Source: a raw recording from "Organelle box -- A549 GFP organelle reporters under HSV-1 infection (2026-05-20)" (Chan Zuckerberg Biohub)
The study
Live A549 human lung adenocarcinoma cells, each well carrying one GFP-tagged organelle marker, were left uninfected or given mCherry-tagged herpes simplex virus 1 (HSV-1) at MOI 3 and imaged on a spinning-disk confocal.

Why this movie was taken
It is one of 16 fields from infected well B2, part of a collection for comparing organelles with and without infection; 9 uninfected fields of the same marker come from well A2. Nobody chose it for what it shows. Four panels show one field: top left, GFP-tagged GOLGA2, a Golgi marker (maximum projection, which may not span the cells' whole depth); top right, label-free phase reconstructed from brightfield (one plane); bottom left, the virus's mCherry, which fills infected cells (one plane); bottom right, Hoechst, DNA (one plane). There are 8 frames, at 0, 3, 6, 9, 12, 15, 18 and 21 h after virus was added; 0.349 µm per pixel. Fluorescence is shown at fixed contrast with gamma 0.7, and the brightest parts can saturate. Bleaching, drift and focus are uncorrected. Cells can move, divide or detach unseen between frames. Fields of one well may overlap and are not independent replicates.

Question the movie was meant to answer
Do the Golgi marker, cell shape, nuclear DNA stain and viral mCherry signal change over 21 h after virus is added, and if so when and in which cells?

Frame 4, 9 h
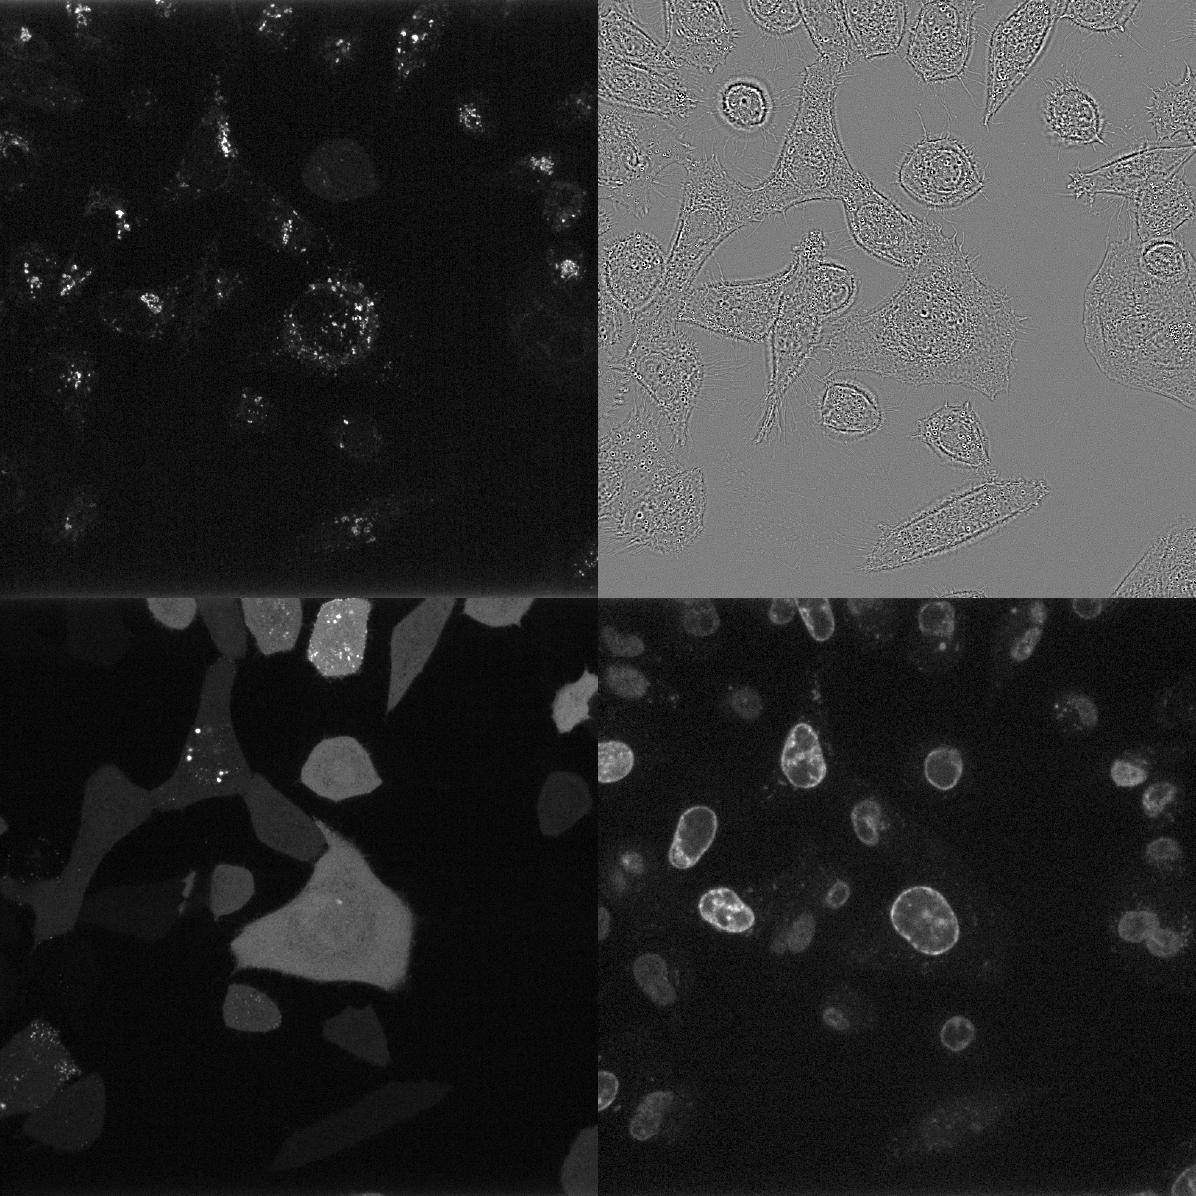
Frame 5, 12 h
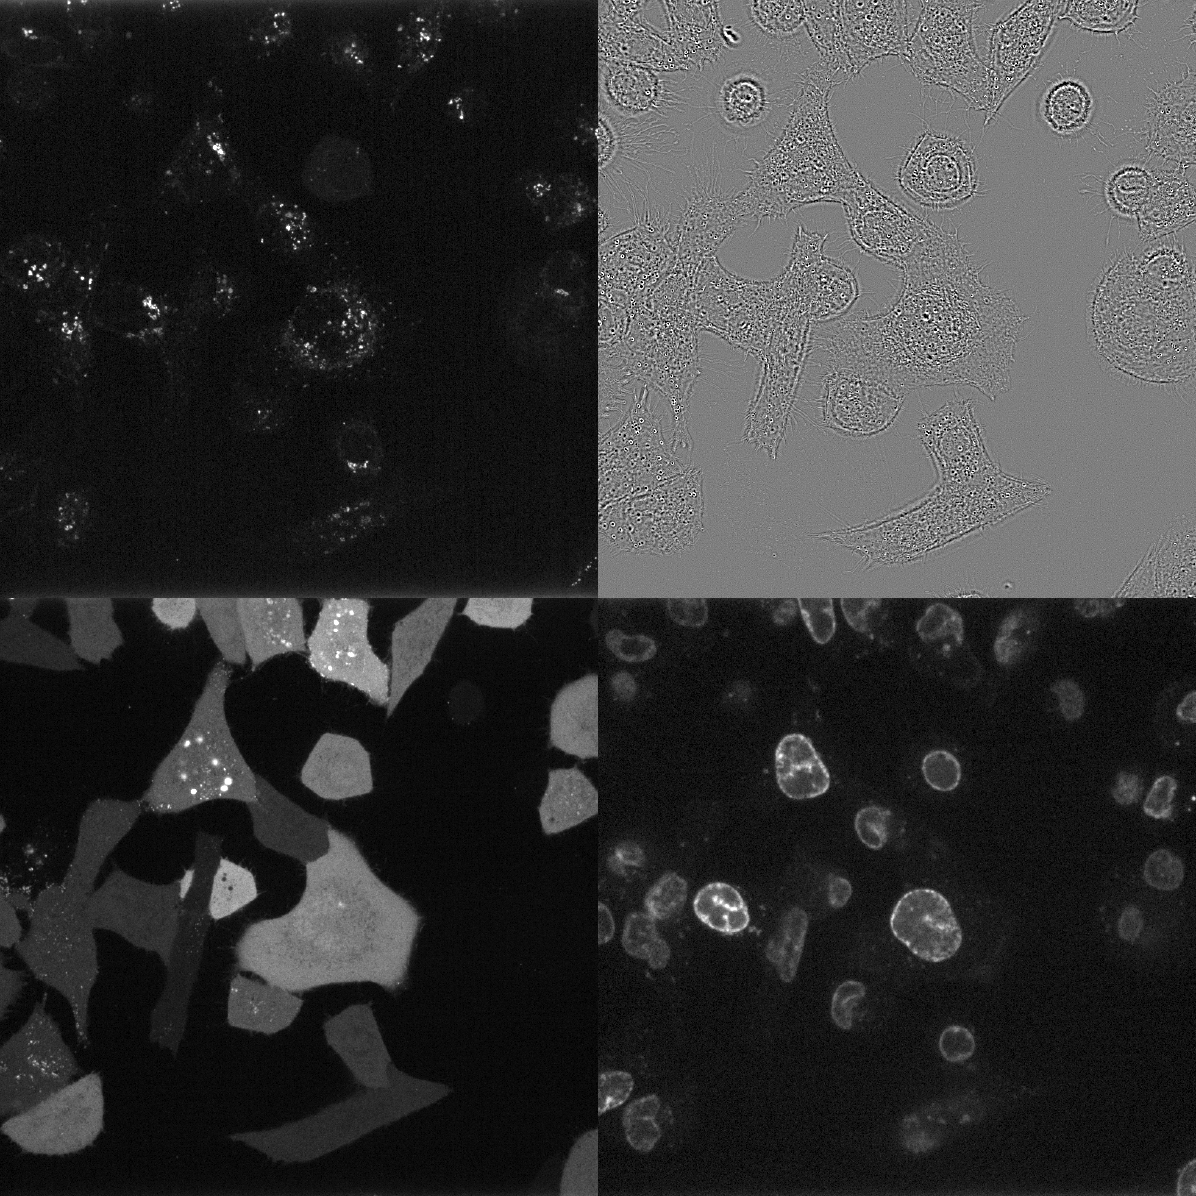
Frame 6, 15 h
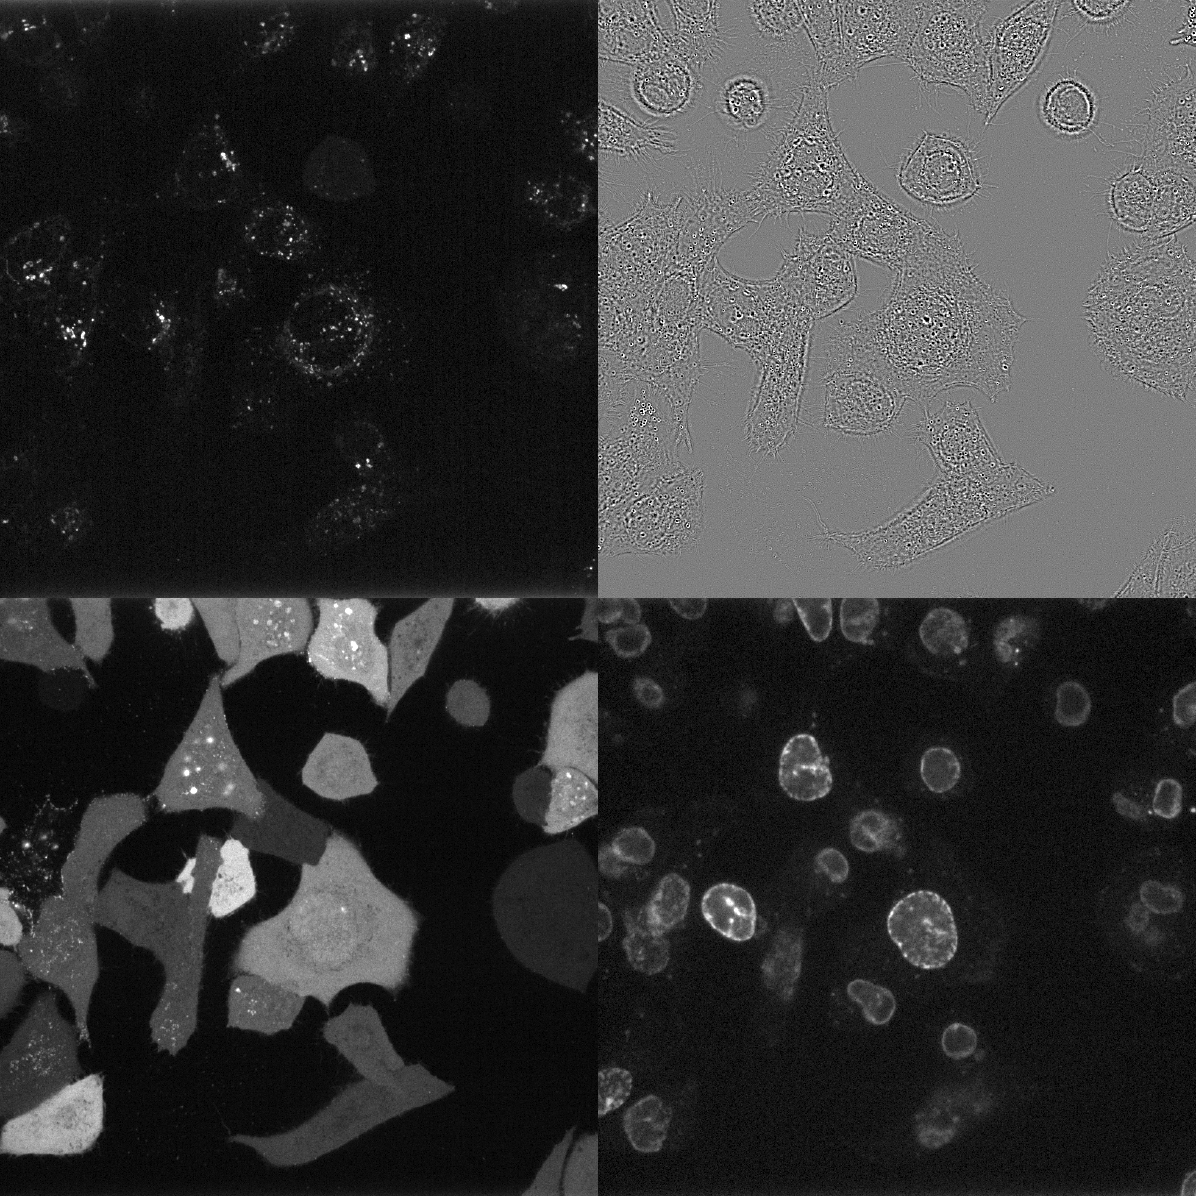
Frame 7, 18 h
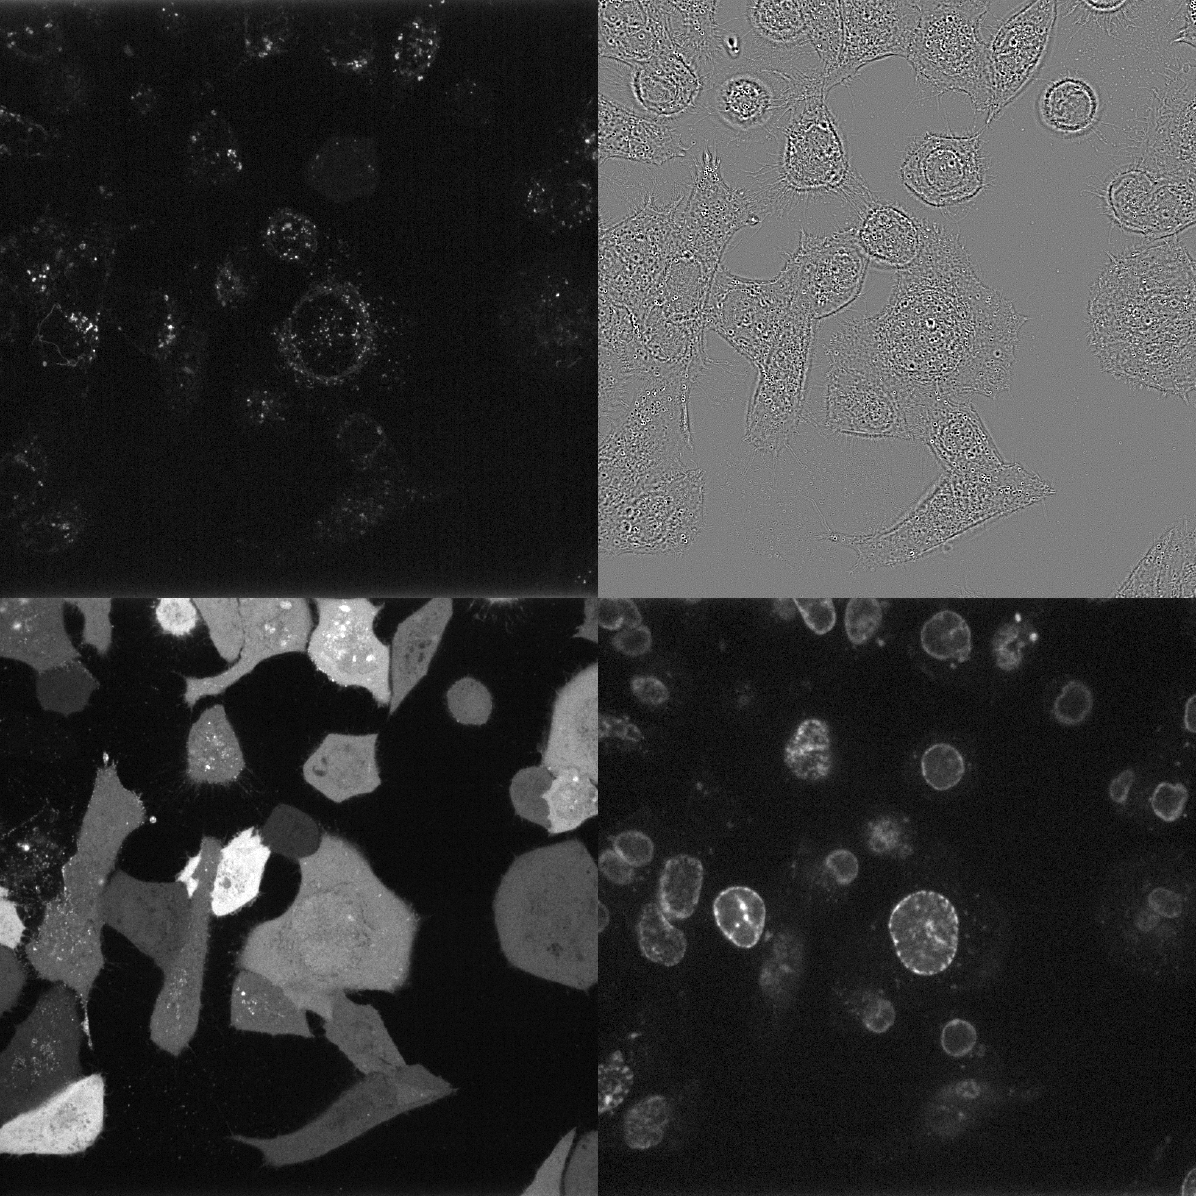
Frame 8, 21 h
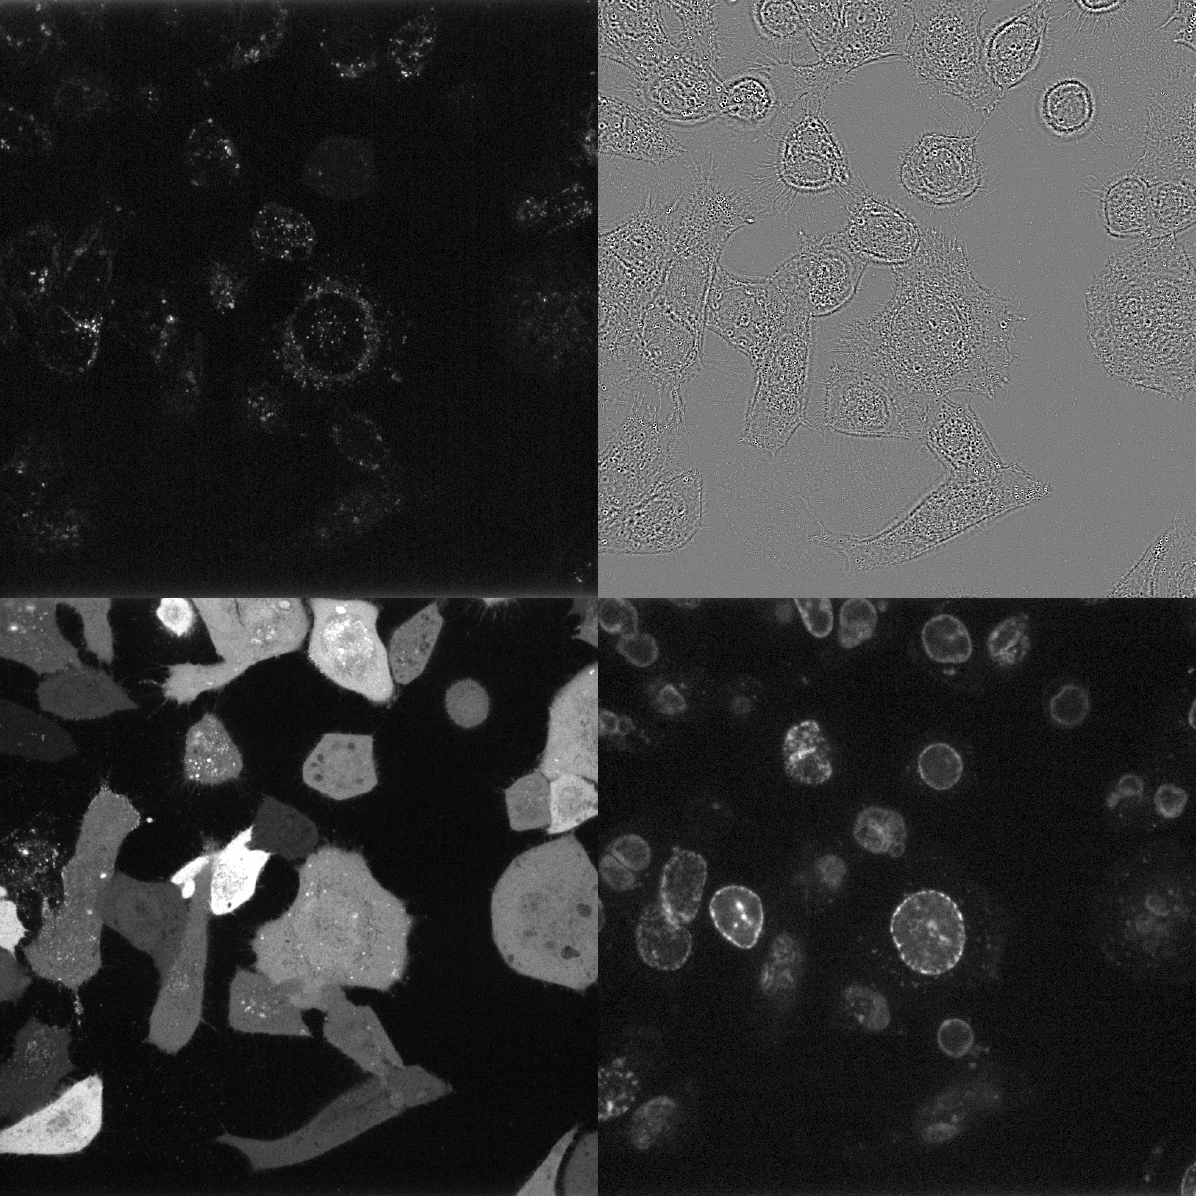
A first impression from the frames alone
A persistently dim mCherry cell still disperses its Golgi and remodels its chromatin. Frames: the linking cell is faintly positive at 9 h and stays dim to 21 h beside much brighter cells, yet its GOLGA2 goes from coarse specks at 12 h to a ring round the nucleus by 15 h, and its nucleus is remodelled. Dispersal persists after the cell rounds at 18 h and partly re-spreads at 21 h. Inference: Golgi and nuclear change may need little of the tagged protein, or depend on stage or an early viral product; alternatively the mCherry signal poorly reports infection in this cell.

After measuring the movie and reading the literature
Dim virus-reporter cells still scatter their Golgi
In herpes-infected lung cells, a cell whose virus-reporter glow stopped rising early at about a quarter to a third of the typical level still reorganised its nucleus and then scattered its Golgi, as did 10 of 11 similarly dim cells at 18 hours but only 9 of 14 at 21 hours.

Can a cell with little viral mCherry still undergo the Golgi and nuclear changes of HSV-1 infection? Cause cannot be tested here: the tagged protein is unnamed, and there is no stain, inhibitor or virus yield. So 'little protein is enough' and 'an early product does it' remain guesses.

What is seen in this one cell is clear. Its reporter is just visible at 6 h and stops rising at 12 h near 0.09, while the infected-cell median climbs to more than three times that. At 6 h its nucleus has dark pockets and a rim while the Golgi is one mass. The Golgi starts to break at 9 h, is in coarse specks at 12 h and lies all round the nucleus from 15 h; its largest piece falls from 97% to about 20% of the signal. This persists as the cell rounds and partly re-spreads. The reader's description holds, except that the reporter appears earlier and the 'ring' is scattered puncta.

Processing is unlikely to have produced it. Maximum projection can only merge Golgi pieces in overlap, so it should hide breakup (inference), and artificial dimming makes Golgi look more compact. The mCherry is one plane, but is uniform and unchanged while the footprint nearly halves. Rounding at 6 h left the Golgi compact.

Across four fields, dim cells with broken Golgi number 15/22, 12/16, 10/11 and 9/14 at 12, 15, 18 and 21 h; bright cells 20/25, 29/37, 31/40 and 40/50; controls 7/52, 11/61, 11/61 and 14/65. Thus most, not all, dim cells disperse; at 12 and 21 h the dim fraction is lower than the bright, and a moderate dose effect remains possible.

Early on, compactness does fall with reporter level (rho -0.57 and -0.59 at 6 and 9 h). Matching cells by reporter onset weakens this to -0.25 and -0.26 at 9 h, not significant, and to about zero from 12 h; earlier-onset cells are the more dispersed at 9 h (0.36 versus 0.58). Stage is therefore the simpler explanation. Tracks are automatic, sampled every 3 h, and from one well.

The nearest opened paper, PMC7948757, already shows Golgi fragmentation at the last of four stages and wide stage differences between cells. PMC12153267 shows low-reporter cells that replicate viral DNA. What is left is the live, per-cell comparison with reporter level. It is a modest extension, with a practical warning: late reporter brightness poorly predicts organelle damage.

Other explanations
1. Focal-plane artefact makes the cell dim: about 4%. mCherry is uniform from edge to centre and stays 0.087-0.092 while footprint goes 547, 297, 361 µm². No z-stack was available.

2. Rounding scatters the Golgi: about 5%. Round at 6 h with compact Golgi; dispersed while spread at 12-15 h.

3. Bleaching or weak GFP mimics breakup: about 2%. Tested: dimming 0 h signal to 0.5 and 0.3 makes the Golgi score MORE compact (infected 0.88 to 0.95 to 0.98), so the bias runs against the finding.

4. Neighbour's signal or mistaken identity: about 3% for this cell (sharp uniform patch); higher for automatic tracks.

5. Dispersal graded with reporter dose: about 20%. Pooled 6-12 h data support it, and the onset-matched values at 9 h keep the same sign (-0.25, -0.26), but not beyond.

6. Threshold: some viral product above a low level triggers dispersal. About 40% as mechanism; overlaps the main explanation and cannot be separated here.

7. Stalled, non-productive infection with cell changes still under way: about 20%; untestable here.

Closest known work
NEAREST: PMC7948757 (opened in passages), two-colour timestamp HSV-1 in fibroblasts. Golgi compacts over stages 1-3 and fragments at stage 4; cells at one time are in different stages; compact versus fragmented was scored by largest-fragment area, close to my measure. Same: stage orders breakup. Left as new: live GOLGA2 in A549 to 21 h, with compactness set against each cell's own reporter level after matching for onset.

PMC9262197 (opened in passages): GM130 (=GOLGA2) and TGN46 disperse late in fixed U2OS cells.

PMC12153267 (opened in passages): HeLa sorted by a late-protein reporter; low-reporter fractions still replicate viral DNA (57.8-fold rise f1 to f3) but fail in capsid maturation. Closest for 'dim but infected'; no Golgi match.

PMC6570482 (opened in passages): extreme cell-to-cell variation in viral expression; no Golgi match.

PMC10374626 (opened in passages): HSV-1 single-cell image features including GM130; no dispersal-versus-level result in passages returned.

PMC6832731 (opened in passages): live chromatin displacement as replication compartments form.

PMC5671993 (opened): no match to search words.

PMC2882321 (abstract only): ICP0 dismantles microtubules.

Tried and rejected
Chromatin-before-Golgi as a general rule is not kept: by automatic tracking, chromatin first in 20, same frame 19, after 8 of 47, and Golgi onset also fired in 9 of 40 control tracks. It is kept only for the target cell. Rim-to-core Hoechst ratio rose in controls too (0.79 to 0.93) and was dropped. First cell counts included split nuclei and duplicate tracks (21 of 70); merging gave 17 of 58, with a possible duplicate remaining. Field-overlap test: correlations 0.35-0.45 versus 0.56 for a positive control at a check, and 0.44-0.52 with inconsistent shifts at; no overlap demonstrated, small overlap not excluded. A check and parts of checks failed with errors and were rerun.

